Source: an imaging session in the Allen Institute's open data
# VIP cells in mouse V1 grade the conflict between a moving patch and its background

When a small patch of dots moves against the dots around it, something is probably there. In this mouse, a class of inhibitory neurons in primary visual cortex (V1) reported such disagreement in a graded way. These neurons, the VIP cells, responded more than twice as strongly when patch and background moved in opposite directions as when they nearly agreed, provided the dots within each moved as one. Three quarters of the active VIP cells sampled in V1 took part.

The same hour held two further surprises. A separate set of VIP cells, commoner at depth, was most active when the background failed to appear at all. And one direction of background motion made the mouse run, yet VIP cells, well known for their activity during running, responded little to the first second of those runs.

## The circuit and the experiment

VIP cells are named for the vasoactive intestinal peptide they make. Other work has established that they mainly inhibit somatostatin (SST) interneurons, which in turn inhibit both the excitatory pyramidal cells and the VIP cells themselves. SST cells pool activity over a wide stretch of cortex and favour large patterns. The two classes thus form a seesaw, and when the VIP side wins, nearby pyramidal cells are released from inhibition. Only VIP cells were recorded here, so every statement below about their partners is an inference.

The recording, from the Allen Institute's OpenScope programme, followed the calcium indicator GCaMP6f for 69 minutes in one adult female mouse. She was head-fixed, free to run on a disc, and had no task. There were 113 distinct, active cell bodies: 37 in V1 and the rest in three higher visual areas, anterolateral (AL, 23), rostrolateral (RL, 21) and anteromedial (AM, 32). Each area was imaged at two depths, 151–175 µm (79 cells) and 273–277 µm (34 cells).

After small mapping gratings, large gratings and blank screens came 2,024 one-second displays of moving dots on a dark screen, half a second apart and in random order. A display was a large field, a small central patch, or both moving in different directions. Usually either all the dots or 60% of them shared a direction, a fraction called coherence. Direction names assume the usual layout of this rig, in which "front to back" is the flow a mouse sees when running forward.

The mapping gratings revealed excitatory receptive fields, the parts of the screen that drive a cell, in 88 cells. Those in V1 lay on or near the central patch, and those in AL partly overlapped it. AM cells looked about 20° below it and RL cells 40° or more in front of it. A "response" below is the rise from the level just before a display, averaged over 0.3–1.05 s, as a percentage of the cell's resting fluorescence. Error bars, bands and ± values are standard errors.

## V1 cells respond more the more the two motions disagree

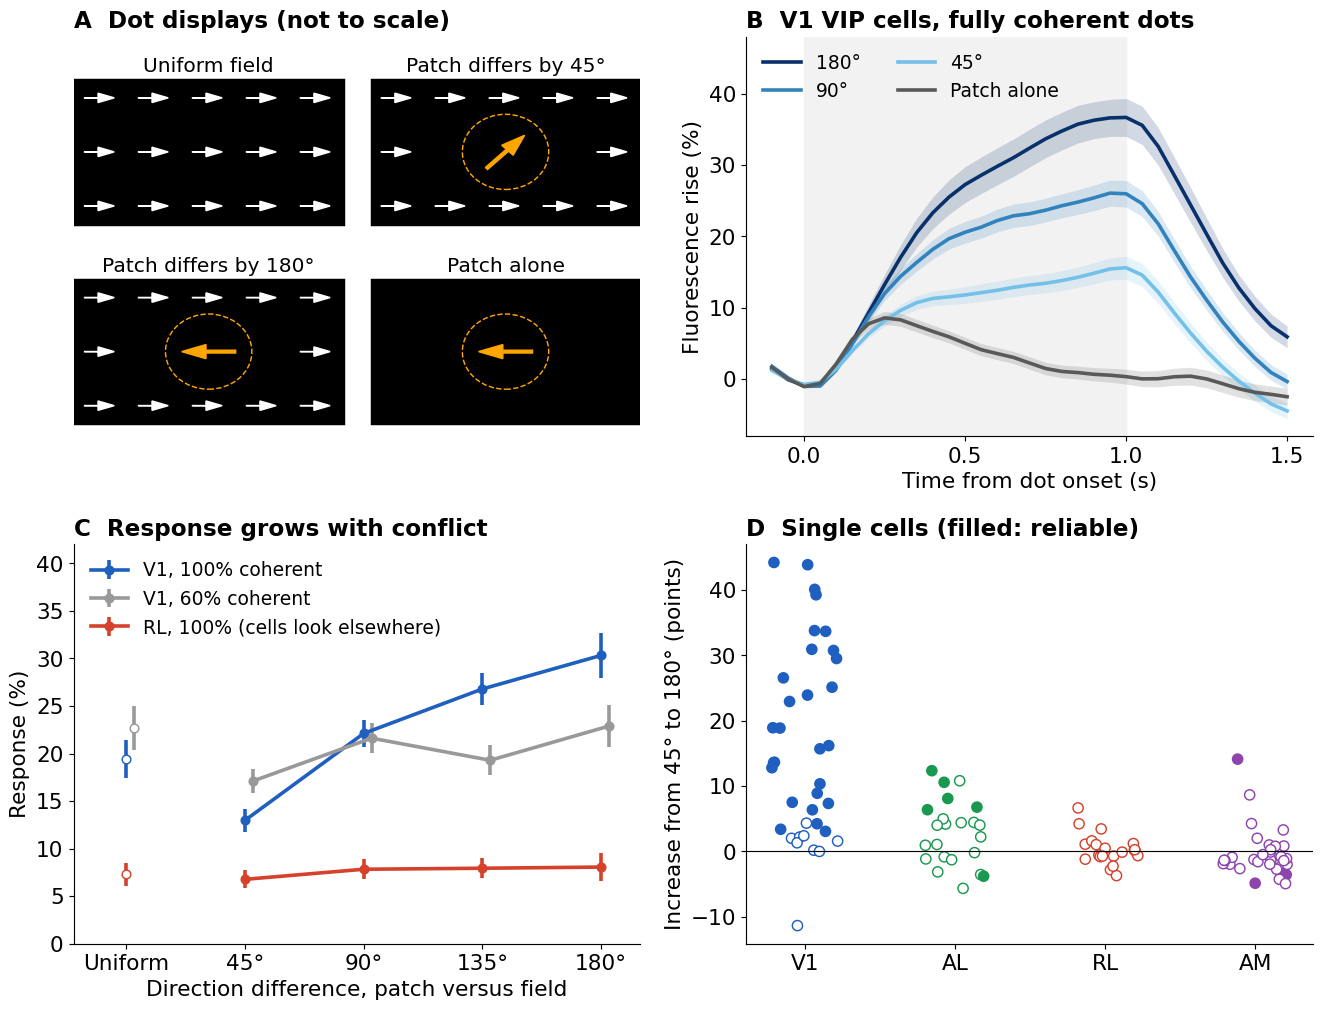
With fully coherent dots, V1 VIP cells responded by 13% when patch and field differed by 45°, by 22% at 90°, by 27% at 135° and by 30% when they were opposed. The increase was reliable in 28 of the 37 cells, and no cell reliably showed the reverse. It depended on the relation between the two motions. After allowing for each direction separately, and for running and pupil size, the increase from 45° to 180° was still 16.5 ± 1.8 percentage points.

The conflict signal came slightly after the response itself. Overall activity reached half its peak 0.25 s after the dots appeared, and the part due to conflict did so at 0.35 s, one imaging frame later. It was equally strong in both halves of the dot series. Running enlarged it to 27 points, but 7 points remained in the motionless mouse. Conflict changed neither running speed nor pupil size, and the signal was five times larger in the cell bodies than in the tissue around them.

Cells in RL and AM, most of which looked elsewhere, showed no average effect. The signal is therefore local and not a general alarm, although this says nothing about what those areas would do with a patch in their own receptive fields. AL showed a weak version, about 3 points.

Several results complicate the picture. At 60% coherence the adjusted increase shrank to about 3 ± 2 points. It was also weak when the field moved front to back: 5 ± 3 points, against about 20 for the other three field directions. A uniform field gave 19%, more than a 45° difference, so a slight mismatch added nothing. Finally, a field of dots with no shared direction, shown on only 44 trials, gave 27% without any patch. These cells may thus report mixed motion of any kind, whether or not it outlines an object.

With gratings, V1 VIP cells are known to respond more when a stimulus differs from its surround, and to relieve pyramidal cells of SST inhibition as a result (Keller et al., 2020, Neuron). This session suggests that the same circuit handles motion direction, even in dots that have no orientation. Probably a patch that agrees with its background recruits SST cells, which hold VIP cells down, while an opposed patch escapes that suppression. The short lag would fit a comparison made through horizontal or feedback connections. Noisy dots may fail because they already contain many directions everywhere.

## Large dot fields excite cells that large gratings suppress

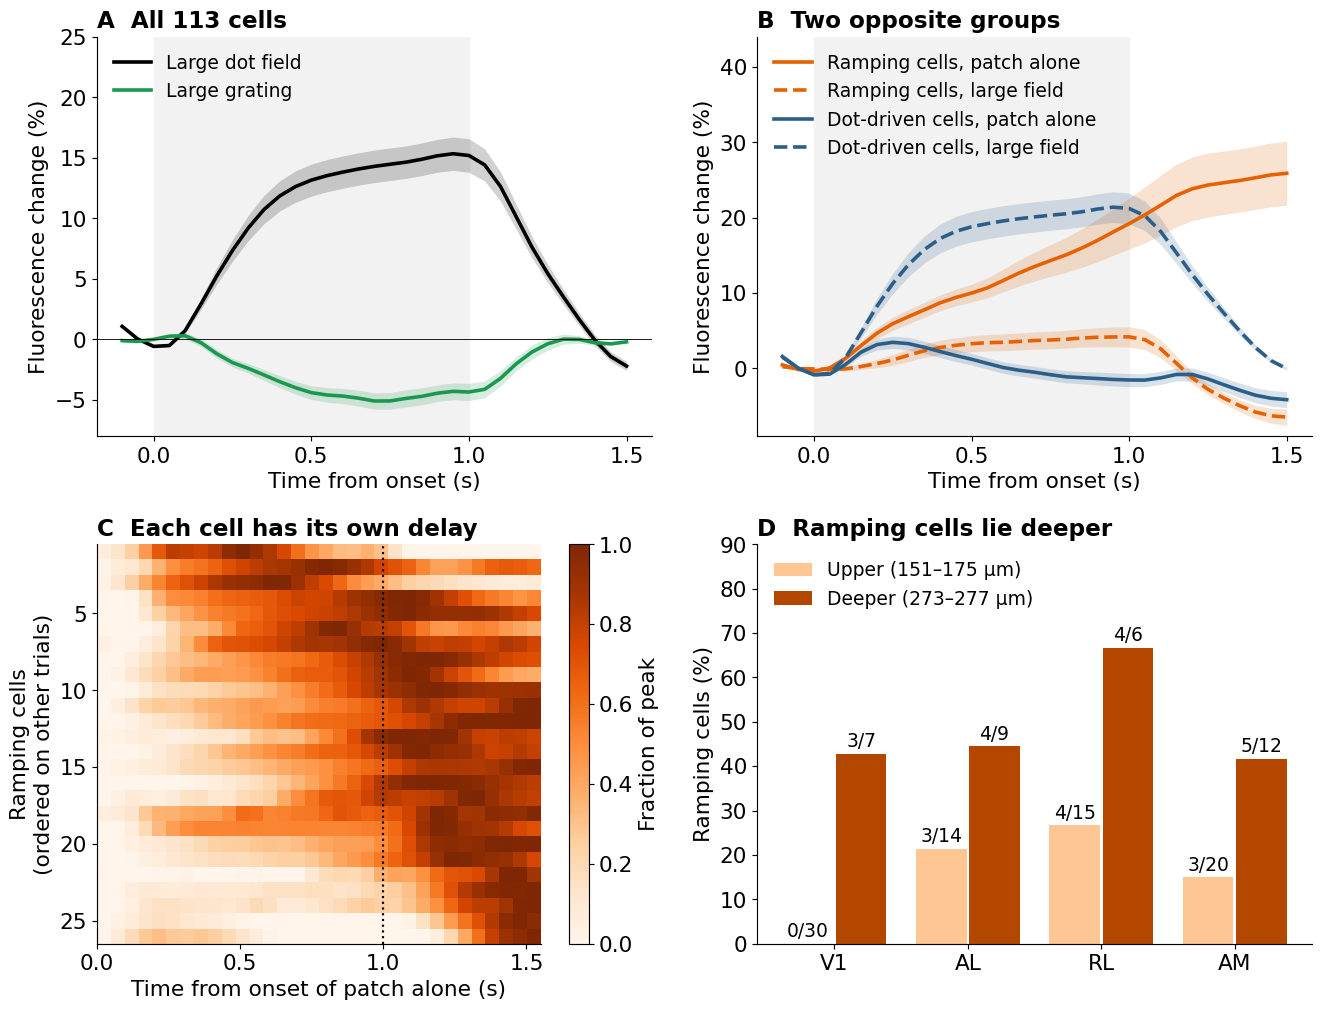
VIP cells have a reputation for preferring small stimuli (Dipoppa et al., 2018, Neuron) and for being suppressed by large, high-contrast gratings (Millman et al., 2020, eLife). The gratings here agreed. They reliably suppressed 36 cells and excited one, for an average change of −4%. Suppression was plainest in the higher areas, where it affected 31 of 76 cells. V1 cells were nearly silent at the time and had little activity to lose.

Large dot fields had the opposite effect, even when the mouse was still. Activity rose in 101 cells and fell in six, for an average of +14%. Part of this may be recovery from the previous display, especially in AM, which rose almost as much without the field. But 85 cells, including 27 of those that gratings suppressed, responded more to the field than to the patch alone. The 22 V1 cells with receptive fields closest to the patch responded by 24% to displays with the large field, but by only 5% to the patch alone, which evoked a brief burst that faded within the second.

Size alone therefore does not decide whether VIP cells are silenced. A plausible explanation is that scattered dots act like a weak stimulus, too sparse to tip the seesaw toward SST cells, much as faint gratings excite VIP cells in the work of Millman and colleagues. The dots also brightened a dark screen, whereas the gratings replaced a grey one, so brightness may contribute.

## A minority, commoner at depth, climbs when the field stays away

On one trial in five the patch appeared alone and most of the screen stayed dark. Over the display and the gap after it, 63 "dot-driven" cells were less active than with the large field, but 26 "ramping" cells were more active. Their activity climbed, on average continuing after the patch had gone, and ended the trial 28 points higher than after a large field. When two such trials came in a row, their fluorescence went from 4% above rest to 34% after the first and 58% after the second. The return of the large field brought it down again. At most one of them preferred conflict.

Ramping cells made up 16 of the 34 deeper cells (47%) but only 10 of the 79 upper ones (13%), a difference that chance would produce about once in a thousand times among independent cells. Every area leaned the same way, and the upper V1 sample contained none. The bias remained among the cells with the cleanest signals, and among those visible at only one depth.

The time to half of peak ranged from 0.2 to 1.35 s, with a median near 0.7 s, against 0.25 s for dot-driven cells. The order of cells repeated across separate sets of trials (rank correlation 0.84), partly because the group is a mixture. The four latest cells stepped up when the patch vanished, and again when a second patch vanished, so they apparently respond to its disappearance. At least three others looked straight at the patch and stopped climbing when it went, like ordinary cells that prefer small stimuli.

The patch is unlikely to drive most of the group, since 14 of the 20 with mapped receptive fields looked about 30° or more away from it. Nor does steady darkness, because they were equally active with grey and black screens, though a delayed response to dimming remains possible. The pupil widened on these trials, but the amount predicted the ramp only weakly (rank correlation 0.25). In the motionless mouse, 23 of the 26 cells kept their preference.

VIP cells in trained mice ramp up when an expected image is omitted (Garrett et al., 2020, eLife). The present ramps appeared within the first hundred trials and halved between the first and last quarters of the dot series. That argues against slow learning, but not against a quickly formed expectation. Recovery from suppression left by the previous field is the simpler account for most of these cells. The depth bias hints at a distinct VIP subtype, but that is a guess.

## RL cells share one preferred direction

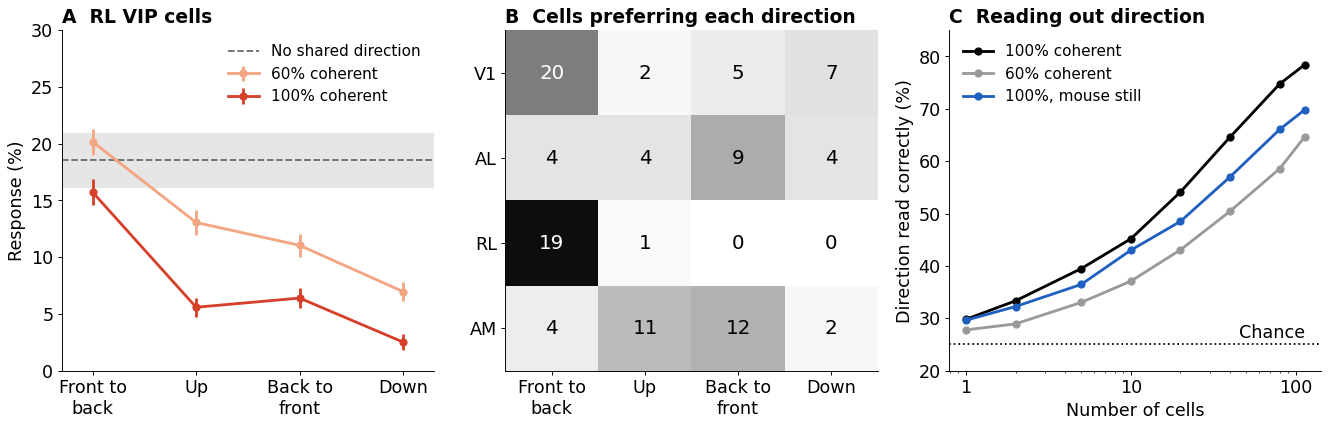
The direction of the large field affected 104 of the 113 cells. In RL the cells were almost unanimous: 19 of the 20 tuned cells preferred front-to-back motion. Averaged over both coherence levels, RL responded by 18% to that direction, by 9% to upward or back-to-front motion, and by 5% to downward motion. Running cannot explain this, because front-to-back motion slowed the mouse. The preference persisted when she was still (9% against 2–4%) and on trials with little eye movement.

Other areas differed. In AM, 23 of 29 tuned cells preferred upward or back-to-front motion, and AL was mixed. V1 leaned front to back (20 of 34 cells), as reported for faint gratings by Millman and colleagues, but that lean disappeared in the still mouse. Each area was sampled at one spot, so these differences could belong to positions in the visual field as much as to areas.

The RL preference seems to arise by subtraction. Dots with no shared direction gave 19%, as much as the preferred direction. Across the four directions, the response fell to 13% at 60% coherence and to 8% at full coherence, with front-to-back motion largely spared. The still mouse showed a smaller version of the same fall, from 8% to 6% to 4%. One possible mechanism is that coherent motion recruits inhibition onto these VIP cells unless it matches the flow of forward travel. That would leave the cortex that views the space ahead most disinhibited while the world streams past in the usual way.

## Direction takes dozens of cells to read out

Although tuning was widespread, single cells were poor witnesses on single trials. Judged on trials not used to learn the cells' preferences, one cell identified which of four fully coherent directions had been shown 30% of the time, against 25% by chance. Twenty cells reached 54% and all 113 reached 78%, or 65% with the noisier dots. The animal's running and eyes alone gave 43%. Yet the cells still reached 70% when she stood still, as much as from an equally small set of mixed trials, so the readout owes little to running.

The conflict signal behaved differently. One V1 cell told a 45° difference from a 180° difference 60% of the time, against 50% by chance. Five cells reached 66%, and all 37 only 71%. Running could be told from rest 67% of the time with one cell, 77% with ten and 85% with all.

The early ceiling on conflict arises because V1 VIP cells signal it with the same sign and also fluctuate together. Their responses to repeats of one display had a median correlation of 0.23 between pairs, so adding cells repeats the same message and some of the same noise. Had they fluctuated independently, the 37 would have reached 94%. Such a population may be better suited to setting the local level of inhibition than to describing the stimulus.

## Back-to-front motion sets the mouse running

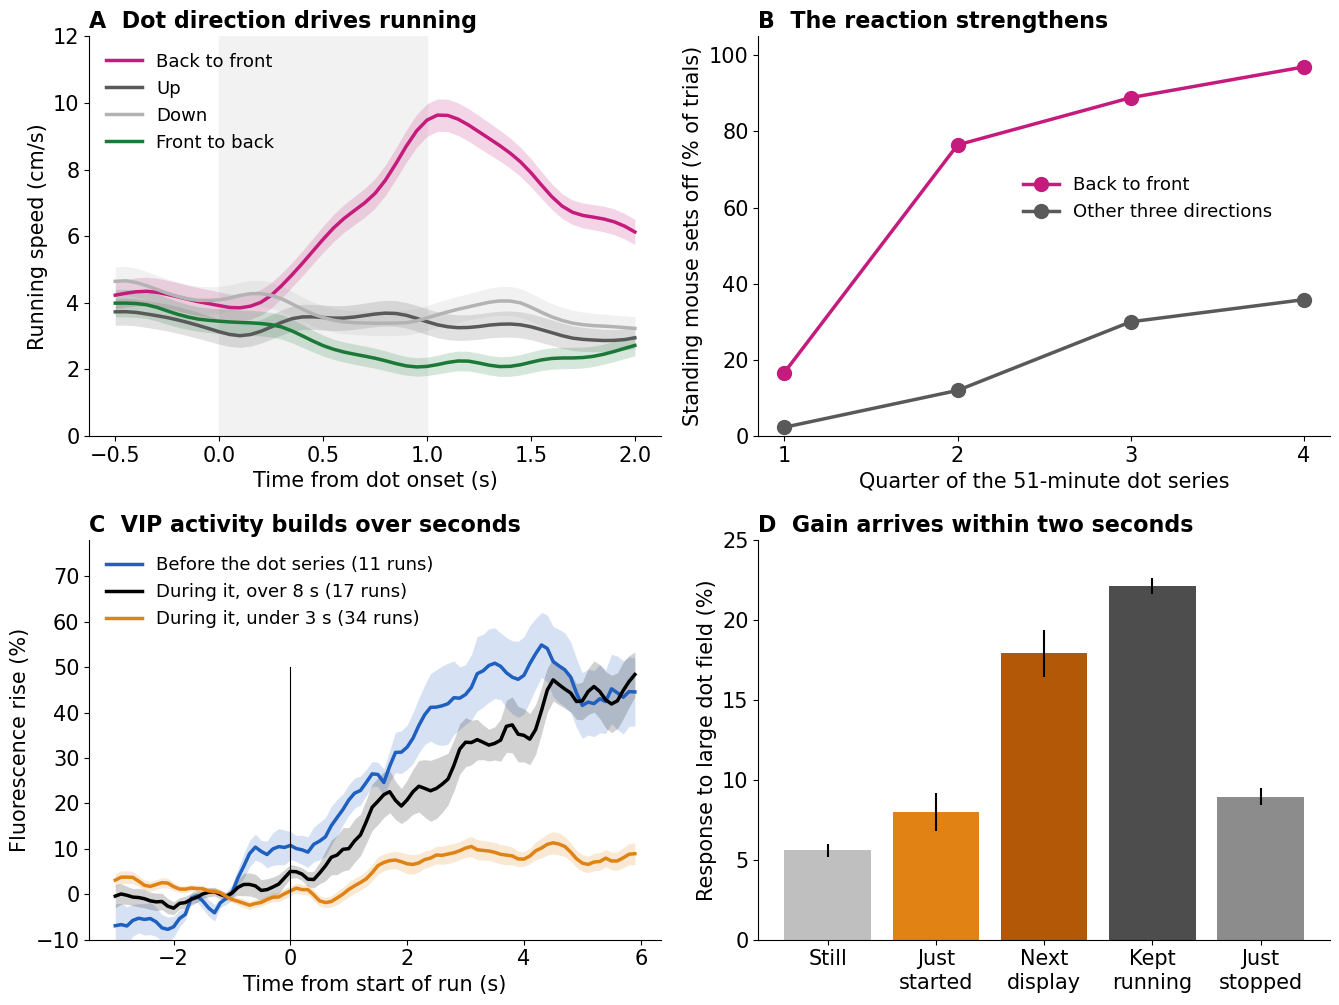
The mouse was no passive viewer. When she was standing and a fully coherent field moved back to front, she set off on 54 of 68 trials (79%). When it moved front to back, she did so on 5 of 73 (7%). Across all fully coherent trials, back-to-front motion raised her speed from about 4 to nearly 10 cm/s, and the opposite motion lowered it to about 2 cm/s. Runs began a median of 0.38 s after the dots appeared. Noisier dots started her on 47% of trials, and the patch alone moving back to front on only 2 of 15.

The reaction grew without any reward. Taking both coherence levels together, back-to-front fields started her on 17% of standing trials in the first quarter of the dot series and on 97% in the last. She also became more restless in general, with starts to the other directions rising from 2% to 36%, so the growth need not be learning.

Mice are known to steer reflexively with moving dot fields (Kirkels et al., 2018, Scientific Reports). This is probably a related stabilising reflex, since a world sliding forward suggests that the body is slipping backward or turning. The disc cannot distinguish forward steps from attempted turns, and nothing here shows that cortex is involved.

## VIP cells follow sustained running more than its onset

As expected from earlier work (Fu et al., 2014, Cell), most VIP cells were more active during running: 92 correlated positively with speed and seven negatively. But during the dot series they came late. Activity in the four areas trailed speed by 1.3–2.6 s, far longer than the quarter of a second that the same indicator needed to report a visual response.

The cells responded to a large field by 6% when the mouse was still, and by 22% when she had been running over the previous three seconds and kept going. When she had only just started, they responded by 8%, although her average speed was similar (7 against 8 cm/s). The gap remained among back-to-front trials alone. By the next display, 1.5 s later, the response had reached 18%, and 15% even for brief dashes. When she had just stopped, it was 9%, although her pupil was still nearly as wide as during running. Neither present speed nor pupil size alone therefore accounts for the nearly fourfold gain.

In the first 1.5 s after a start from prolonged rest, activity rose by 1% for runs shorter than 3 s and by 9% for runs longer than 8 s, though both began at the same speed. Long runs went on to 34% after three to four and a half seconds, by which time the brief ones had ended. The cells were not always late. In the 11 runs before the dot series, activity typically began rising about a second before she set off, and averaged 17% over the first 1.5 s.

Fu and colleagues traced the running signal in VIP cells to acetylcholine from the basal forebrain. A reasonable guess is that this system leads the rare runs of a quiet mouse but trails the frequent, abrupt starts of a restless one. The reflex alone does not explain the delay, since other runs during the dot series recruited the cells about as slowly.

## What this adds up to

In this one mouse, VIP cells were more than a single arousal signal. Running raised their gain within about two seconds, while the local pattern of motion decided, within a few tenths of a second, which of them used it. V1 cells favoured conflicting or disordered motion, RL cells favoured front-to-back flow or disorder, and a mixed group, commoner at depth, rose when wide-field input paused. The depth and area differences rest on small samples and need other animals. Whether these signals actually release pyramidal cells, and help a moving object stand out, remains to be tested.

